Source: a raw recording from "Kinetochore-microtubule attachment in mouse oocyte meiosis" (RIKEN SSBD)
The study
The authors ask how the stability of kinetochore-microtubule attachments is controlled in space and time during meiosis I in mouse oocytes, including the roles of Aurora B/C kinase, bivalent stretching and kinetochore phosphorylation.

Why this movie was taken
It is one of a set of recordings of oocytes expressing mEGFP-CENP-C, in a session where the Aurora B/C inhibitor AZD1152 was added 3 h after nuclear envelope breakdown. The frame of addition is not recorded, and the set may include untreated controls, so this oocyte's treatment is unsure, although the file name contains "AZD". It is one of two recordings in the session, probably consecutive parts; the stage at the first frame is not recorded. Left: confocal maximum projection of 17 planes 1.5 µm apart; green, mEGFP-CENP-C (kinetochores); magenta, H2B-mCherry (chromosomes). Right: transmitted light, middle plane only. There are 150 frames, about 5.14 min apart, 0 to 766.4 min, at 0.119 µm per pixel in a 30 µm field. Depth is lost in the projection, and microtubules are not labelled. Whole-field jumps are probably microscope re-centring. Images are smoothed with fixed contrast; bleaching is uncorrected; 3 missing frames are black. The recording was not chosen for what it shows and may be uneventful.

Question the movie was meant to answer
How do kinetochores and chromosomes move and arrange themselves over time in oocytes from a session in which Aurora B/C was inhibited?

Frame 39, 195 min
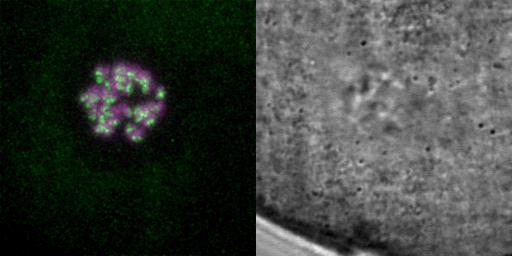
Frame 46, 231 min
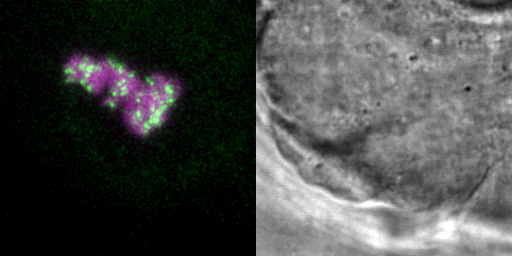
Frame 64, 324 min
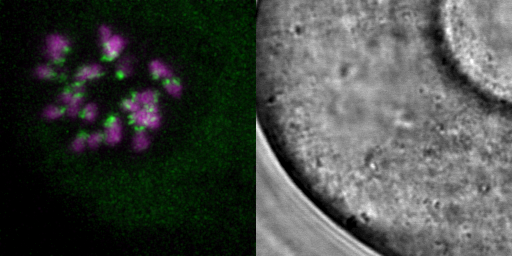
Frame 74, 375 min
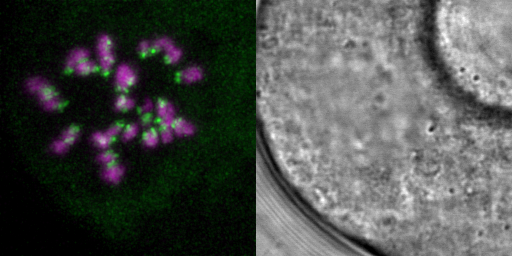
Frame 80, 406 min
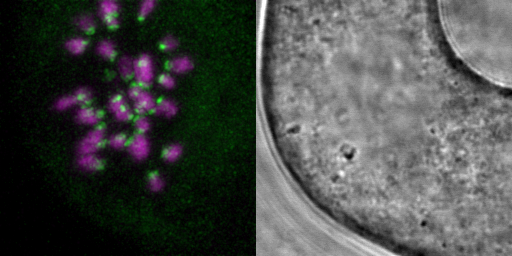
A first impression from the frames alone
Polar body lobe retracts and the two anaphase chromosome sets fall back together. Seen: cortical folds outline a lobe around the chromatin from 206 min (216 and 231 min). One notch remains at 237 min, and the visible outline is smooth by 262 min. Over the same time the two sets stretch to 18 or 19 µm, then shorten to about 13 µm and merge, roughly 0.3 µm/min, before dispersing. About 55 to 60 CENP-C foci are later resolved, more than the 40 sister kinetochores of one set. Known: a polar body that starts and retracts has been reported in mouse oocytes with Aurora B/C inhibited. Inference: loss of the central spindle and loss of the furrow may be one event, because the sets shorten as the furrow vanishes. Not shown: this oocyte's treatment, or the whole cortex.

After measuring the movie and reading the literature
A mouse egg takes back its polar body
In one mouse egg cell, a bulge forms around the separating chromosomes as if to pinch off the small cell that should carry half of them away, then the bulge disappears and the two chromosome groups rejoin and scatter, a failure already described when Aurora B/C enzymes are disabled.

One oocyte begins to divide and then undoes it. Its chromosomes sit in a broad array beneath a smooth cortex, compact from about 15 to 9 µm by 206 min, and the cortex indents. Over the next five frames folds outline a lobe around chromatin that is separating into two joined masses. A single notch remains at 237 min and the outline is clean by 262 min. Kinetochores reach a projected span of 17.8 µm at 242 min, draw in to 10-12 µm by 257-262 min, then scatter across about 24 µm by 309 min. The reader's description is confirmed in this one event.

What cannot be tested comes next. Depth is lost, only one plane of cortex is seen, and microtubules, membrane and treatment are unknown. The projection could itself have produced part of the shortening and apparent merging: one mass is out of focus at 216-221 min and the axis rotates throughout. It also hides DNA content, since signal halves during compaction before the sets part.

Did both sets remain? Probably. Neither joined mass leaves the field between separation and fusion, and there is no step loss of signal. The same measure does detect loss in L1, a second oocyte that completes a polar body: its H2B sum falls from 561 to 281 as one set leaves the field. Just after the event H2B is at about its earlier level here, against 70% in L1. Kinetochore counts agree at moderate thresholds (38 rising to 52 here, 39 to 35-39 in L1) but not strict ones: at 16 SD the two oocytes are equal, and no threshold gives the 80 sister kinetochores of two sets. L1's chromatin area also recovers later. I put failed polar body cytokinesis at about 83%; some chromosomes could have been lost. The event is seen in none of the three other movies; two stop before anaphase.

That central spindle and furrow fail as one event is untested. The left notch is gone while the sets are still widest, but a dent persists for two frames, so no order can be claimed.

The phenomenon is established. Mouse oocytes with Aurora B and C disabled begin to extrude polar bodies, fail cytokinesis and retract them, which the authors liken to AZD1152 treatment (PMC3937256). Protrusions also recede when the spindle collapses (PMC6168559). That the inhibitor caused it here is inference. The source paper was not found in the open collection, and the record's abstract does not mention retraction. What remains new is only a frame-by-frame view of kinetochores during the failure, in one oocyte.

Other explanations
1. One set (or much of it) was cut off and lies outside the field (about 6%). Against: neither joined mass leaves over f46-56, and no step loss of signal such as L1 shows. For: strict focus counts do not exceed one set.
2. The sets stay apart and overlap only in depth (about 7%). For: a mass is blurred at 43-44 and the axis rotates; a projection alone can produce shortening and apparent merging. Against: later chromosomes intermix in one field, with no boundary between them in transmitted light.
3. The lobe is a focus or stage artefact, or blebbing unrelated to anaphase (about 4%). Against: five successive frames of folds around the separating chromatin, and comparable folds in L1 at 40-43 that become a real polar body.
4. Within the best explanation, the cause may be phototoxicity, injection, the large round inclusion or spontaneous failure rather than inhibitor. Not excluded. L1 has a similar inclusion, the same imaging and divides, but that is one oocyte.

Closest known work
Nearest opened: PMC3937256, Balboula and Schindler 2014. Same: mouse oocytes with dominant-negative AURKC, which disables AURKB and AURKC, 'began to extrude PBs, but failed to complete cytokinesis and subsequently retracted the PBs' (Fig 8A, Movie S4); extrusion failed in about 95%; likened to ZM447439 and AZD1152 treatment. Differs: the passages read do not follow kinetochores as the sets reunite. What is left as new is only that frame-by-frame view, in one oocyte.
PMC6168559 (opened). Same: protrusions recede in four of four oocytes whose spindle collapsed after protrusion began; it also cites that dominant-negative Aurora B/C oocytes protrude but furrowing fails. Differs: collapse followed forced Cdk1 inactivation.
Yang 2010, known from the reference list of PMC6168559: Aurora-C deficiency causes cytokinesis failure in meiosis I and large polyploid oocytes; cited by PMC3937256 for retraction. Not opened: an id I guessed (PMC2912355) was not in the collection.
Sharif 2010, known from the reference list of PMC11461192: chromosome passenger complex and cytokinesis in mouse oocytes. Not opened (PMC2995614).
PMC11461192 (opened) and PMC3878103 (opened): no retraction passage found.

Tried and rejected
Focus count as proof of more than one set: rejected; it varies from 67 to 23 with threshold and equals L1 at the strictest. My first draft said the excess held at every threshold; that was wrong. Chromatin area as proof: weakened, because it also drops with compaction before separation and recovers in L1. Chromatin blob counts: uninformative because masses overlap (about 26 before and 27 after here; 26-28 before and 19-24 after in L1). Circle fits for furrow depth: unstable. Late H2B sum as DNA content: rejected, signal rises with time in both oocytes. Projected shortening as true speed: rejected, the axis rotates.

